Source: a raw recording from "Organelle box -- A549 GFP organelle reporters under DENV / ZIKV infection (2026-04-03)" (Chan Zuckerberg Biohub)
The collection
Live A549 human lung adenocarcinoma cells, each well carrying one GFP-tagged organelle marker, were imaged in 3D every 6 hours on a spinning-disk confocal in two uninfected wells, one Dengue-virus well and one Zika-virus well. For this marker there are 9 Zika fields (D1), 8 Dengue fields (C1) and 18 uninfected fields (A1, B1). Fields of one well may overlap and are not independent replicates.

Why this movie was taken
It is one field of Zika well D1, not chosen for what it shows. Left: GFP-tagged LAMP1, a lysosome marker, as a maximum projection that may not span the cells' whole depth (gamma 0.7; the brightest parts can saturate). Right: label-free phase, one plane, reconstructed from brightfield. Scale 0.352 µm per pixel. Four frames, at 0, 6, 12 and 18 h after the first; filming began a few hours after virus was added, dose not given. No channel reports which cells are infected. Contrast is fixed across movies; bleaching, drift and focus are not corrected. Cells can move, divide or detach unseen between frames.

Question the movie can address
Do the LAMP1 signal, cell shape or cell number change over 18 h in a Zika-exposed well, and does any change differ from the uninfected and Dengue wells?

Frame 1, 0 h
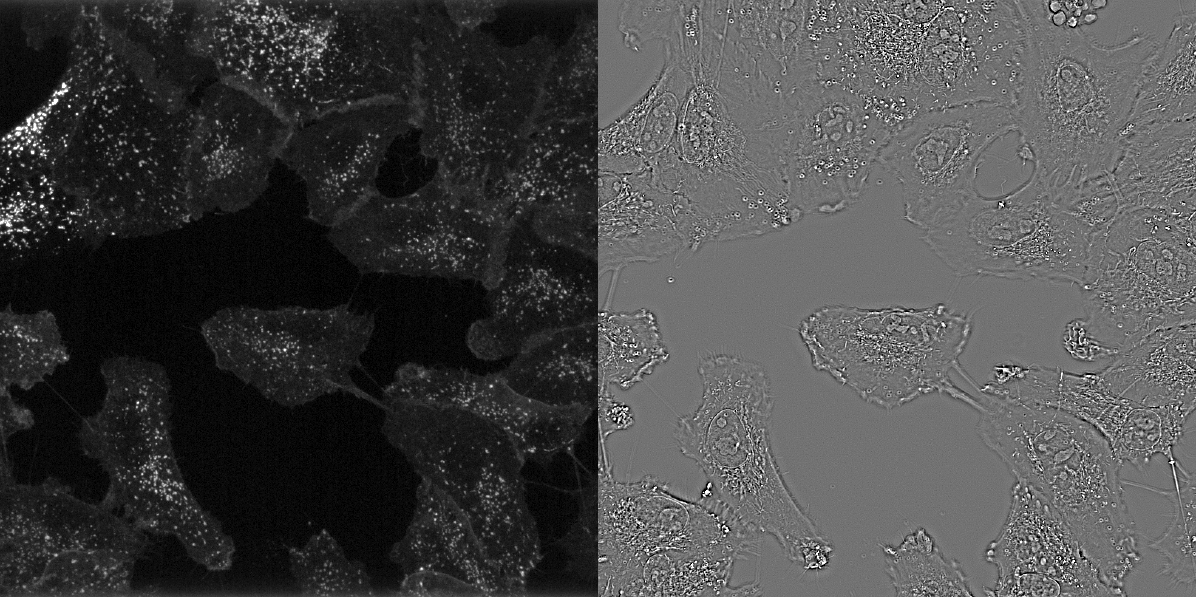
These are A549 lung epithelial cells, each carrying GFP-tagged LAMP1, a glycoprotein of the limiting membrane of late endosomes and lysosomes. Lysosomes receive endocytic and autophagic cargo, digest it in an acidic lumen, and move along microtubules, inward on dynein and outward on kinesins. In other work, Zika virus enters by endocytosis, fuses from acidified endosomes and then replicates on remodelled ER, so the virus meets this pathway early and may later disturb it through autophagy or cell stress. The experiment asks whether lysosomes, cell shape or cell number change over 18 h.

At this first time point, a few hours after virus addition, most cells look adherent and well spread, with nuclei and nucleoli visible in phase. Some form a flat sheet bordering open substrate, while others are elongated and tethered by thin processes. Their lysosomes are mostly separate puncta, loosely gathered near the nucleus in some cells and dispersed in others. Fainter LAMP1 at cell edges probably reflects the surface pool through which some of the protein cycles. A few cells carry much brighter, denser puncta, perhaps from higher reporter expression or more lysosomes. One large cell is already rich in vesicles, and a few compact, blebbed bodies may be dying cells or debris. None of this identifies infected cells.

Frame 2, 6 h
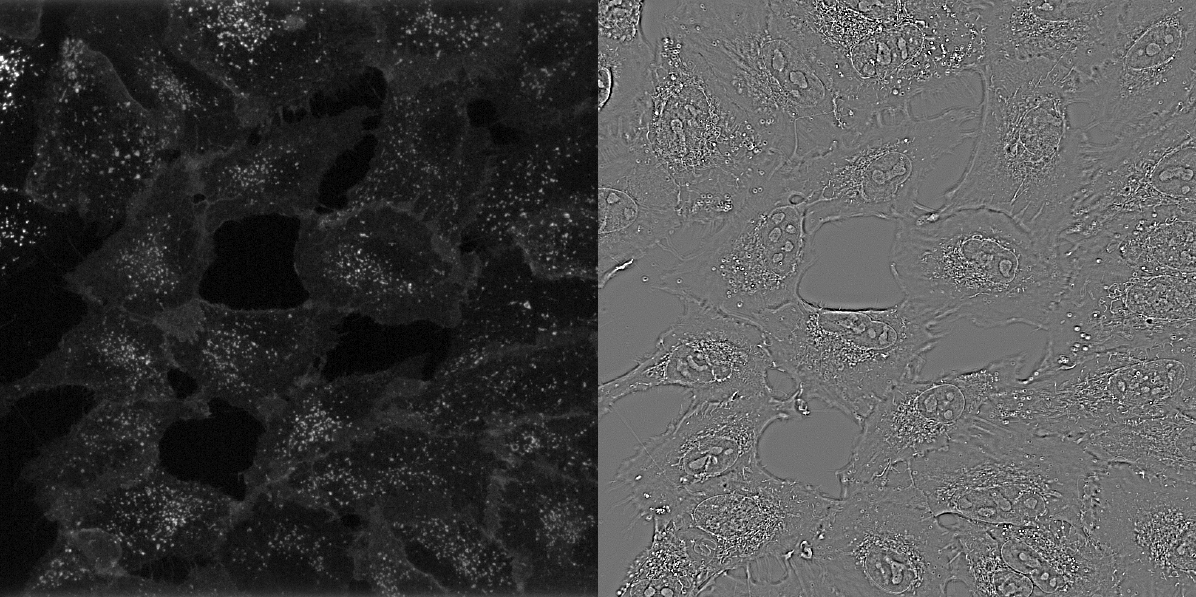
The cells have closed most of the open substrate, turning loose islands into a nearly continuous, flat sheet: bare area falls from about 29% to 12% of the field. More cells now share it, with about 27 nuclei countable against about 18 before, so migration into the field and division probably matter at least as much as spreading of each cell; six-hour sampling hides both. A fixed speck on bare substrate moves only about 9 µm, too little for stage drift to explain the change. Formerly separate cells meet broad, thin neighbours. Several remaining gaps have smooth, concave edges, as expected where contractile actin spans adhesion points, while fine strands bridge others.

Lysosomes remain discrete puncta, often loosely gathered around the nucleus, with thin margins nearly free of them. Faint LAMP1 is stronger along borders where cells appear to overlap, supporting the surface-pool reading. The brightest cell has largely left the field, which removes much of the strongest signal. Elsewhere the brighter puncta are about a fifth dimmer, possibly through bleaching, focus or a changed mix of cells, so this does not show lysosome loss. One large cell's biggest puncta look coarser and blurrier, perhaps also from focus.

Widespread rounding or detachment is absent, and closing a sheet is ordinary for healthy A549 cells, so nothing here points specifically to Zika.

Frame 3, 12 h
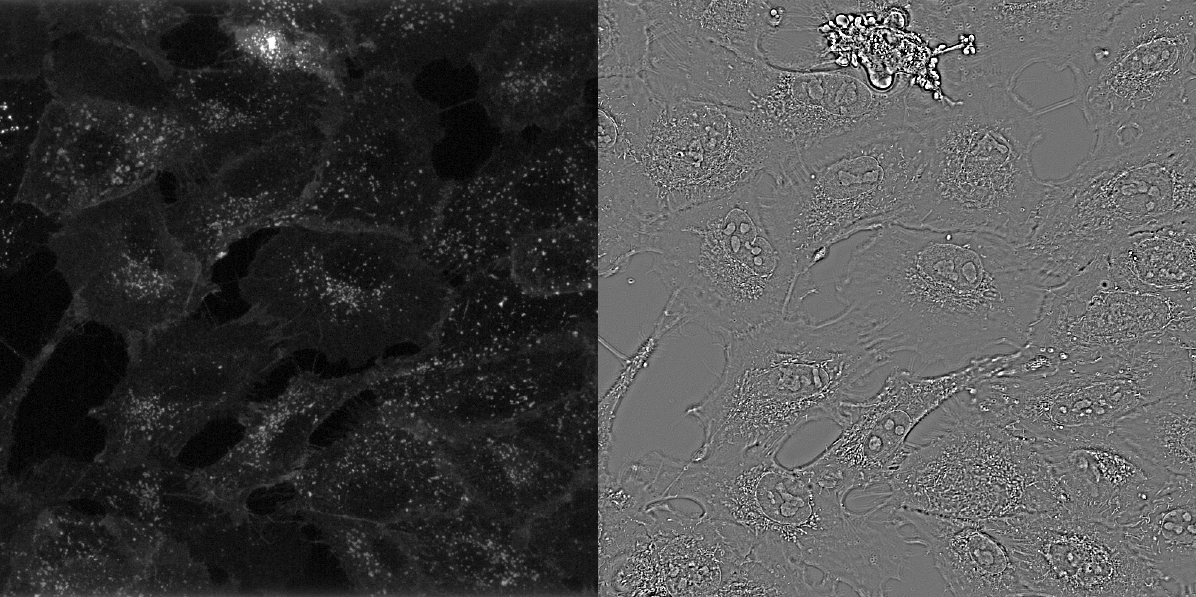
One cell has collapsed and is probably dying, while the rest of the sheet keeps rearranging. Near the top of the field, where two neighbouring nuclei flanked a vesicle-rich zone with bright lysosomes at 6 h, there is now a shrunken, heavily blebbed body whose LAMP1 is concentrated in a bright, partly blurred mass. It is probably one of those two cells, but the frames do not show which of them owned the bright lysosomes. Blebbing and shrinkage suggest apoptosis, in which actomyosin contraction drives blebbing, but no death marker confirms this. Crowded lysosomes need not mean more LAMP1 was made. A single death could be viral or spontaneous.

Neighbouring cells remain flat and attached. They have covered much of the central gap, while a gap near the upper edge has opened to about 700 µm², so total bare area falls only from about 12% to 9%. LAMP1-positive strands across some gaps are probably retraction fibres.

Lysosomes sit beside the nucleus in some broad cells and lie scattered in others, with no overall tightening since 6 h: the typical radius holding half a cell's puncta is about 13 to 15 µm at both times. In the large cell whose puncta were already coarse, they are larger still, about 1.3 µm across against about 1.05 µm before, while puncta in most other cells stay fine. Lysosomes there may have fused or swollen, although focus could broaden them too. One nucleus in a neighbouring cell is notched, which alone says nothing about infection.

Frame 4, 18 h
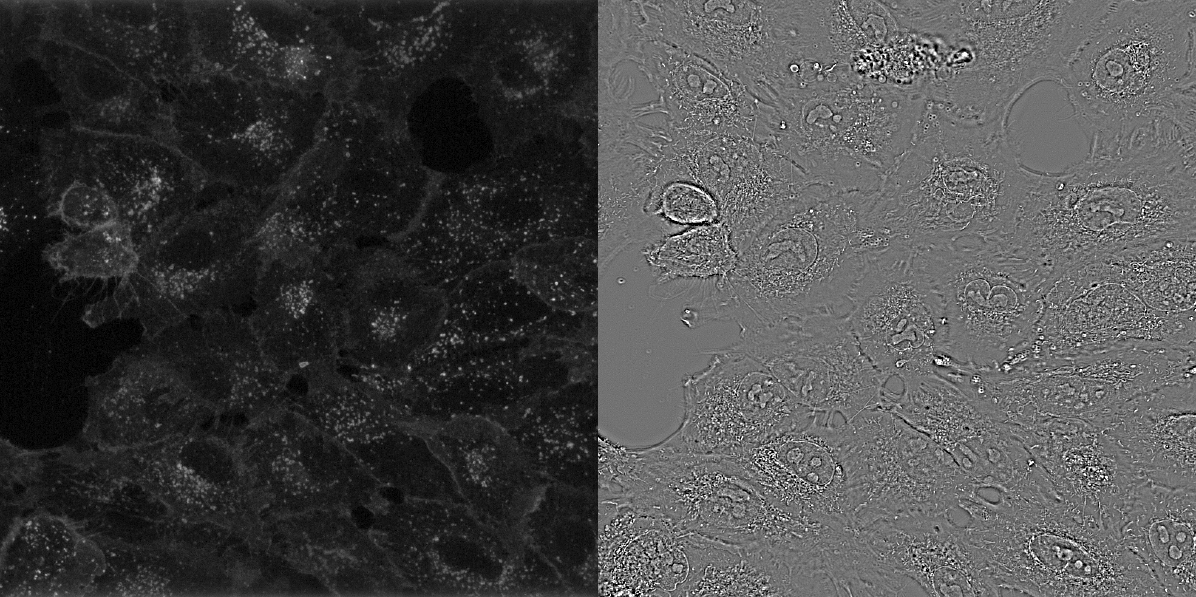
The sheet keeps remodelling as a living epithelium: cells have spread across most of the central gaps, leaving about 7% of the field bare. At one side, the thin cell that crossed the open substrate at 12 h no longer spans it, so the bare patches have merged into one of about 2,100 µm², little different from their combined area before. Beside it sit two compact, touching cells, one smooth and rounded, the other flatter and anchored by LAMP1-positive retraction fibres. They are probably daughters respreading after an unseen division, though partial detachment, perhaps of the thin cell, could look similar. Their brighter LAMP1 rims probably reflect surface membrane gathered up and seen edge-on, rather than new protein.

The collapsed cell is now a smaller, granular remnant without its intense LAMP1 mass, consistent with breakdown or partial loss of the body. Its neighbours remain attached, so death has not visibly spread.

In a few central cells lysosomes form compact clusters beside the nucleus, but elsewhere they stay scattered, and the typical spread per cell is unchanged, so position varies between cells rather than shifting across the sheet. One broad central cell now has a deeply cleft, two-lobed nucleus; what is probably the same cell had a nearly oval one at 12 h. Its lysosomes lie on the side away from the cleft. In other work Zika gathers ER into perinuclear replication compartments (PMC10754076) and draws actin, tubulin and vimentin around the nucleus (PMC10766649). Either might bend a nucleus, but that is a guess; crowding, nuclear folding or two abutting nuclei would also fit.

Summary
LAMP1 marks late endosomes and lysosomes, which digest endocytic and autophagic cargo and move along microtubules. Zika virus uses the endocytic route to enter, as known from other work. At 0 h, the A549 cells formed partial sheets and separate, tethered cells, with mostly discrete lysosomes. By 6 h, bare substrate had fallen from about 29% to 12% of the field and more nuclei were in view, so cell entry or division probably contributed along with spreading; stage drift of about 9 µm was too small to explain it. By 12 h, one cell had collapsed into a blebbed body, probably by apoptosis and probably one of two neighbours flanking a vesicle-rich zone. By 18 h, it was a smaller, granular remnant while its neighbours stayed attached. About 7% of the field remained bare, much of it in one patch at the side, beside a compact pair that may be new daughters. Lysosomes were gathered beside the nucleus in some cells and scattered in others throughout, without a general shift. In one large cell they became coarser by 12 h.

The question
The movie answers for change, but gives no evidence of a Zika-specific effect. Coverage changes most between 0 and 6 h, then more slowly. Countable nuclei rise from about 18 to 27 by 6 h and are about 21 and 29 later, a rough count that movement across the field edge and unclear nuclei make uncertain. The brighter LAMP1 puncta dim by about a third over 18 h, but an uninfected field from well B1 dims by about a quarter, one from A1 hardly at all and a Dengue field by about a fifth; two other Zika fields resemble this one. With so few fields and wells, and cells entering and leaving, this is no clear difference. The B1 field also closes its gaps (about 30% to 10% bare), has a blebbed body with bright LAMP1 at 6 h and a rounded, touching pair at 12 h, so none of these events is peculiar to Zika. The A1 field stays sparse, showing how much uninfected fields vary. No channel shows which cells are infected.

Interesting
1. Lysosome position differs between neighbours, with juxtanuclear clusters in some cells and scattered puncta in others, but the typical spread per cell does not change over 18 h. In other work, starvation gathers lysosomes near the nucleus through dynein (PMC8938454); cell shape or infection could also matter. The difference between cells is clear, its cause unknown. Viral envelope or dsRNA staining in the same cells, with radial lysosome measurements in all wells, would test a link.

2. The cell that collapsed lay in a zone rich in vesicles and bright lysosomes at 0 and 6 h, but a living neighbour may have owned some of them. Lysosomal stress may have preceded death, yet one event could be coincidence, and an uninfected field has a similar body. Frequent imaging with caspase, membrane-integrity and lysosomal-damage (galectin-3) reporters would show the order.

3. One nucleus is notched at 12 h, and one is deeply cleft at 18 h in a cell whose nucleus was probably nearly oval before. The cleft is clear; a viral cause is a low-confidence guess, because folded or grooved nuclei also appear in an uninfected field at 18 h. A nuclear-envelope label with ER and viral dsRNA staining, compared with equally crowded uninfected cells, would separate perinuclear viral compartments from crowding or ordinary folding.

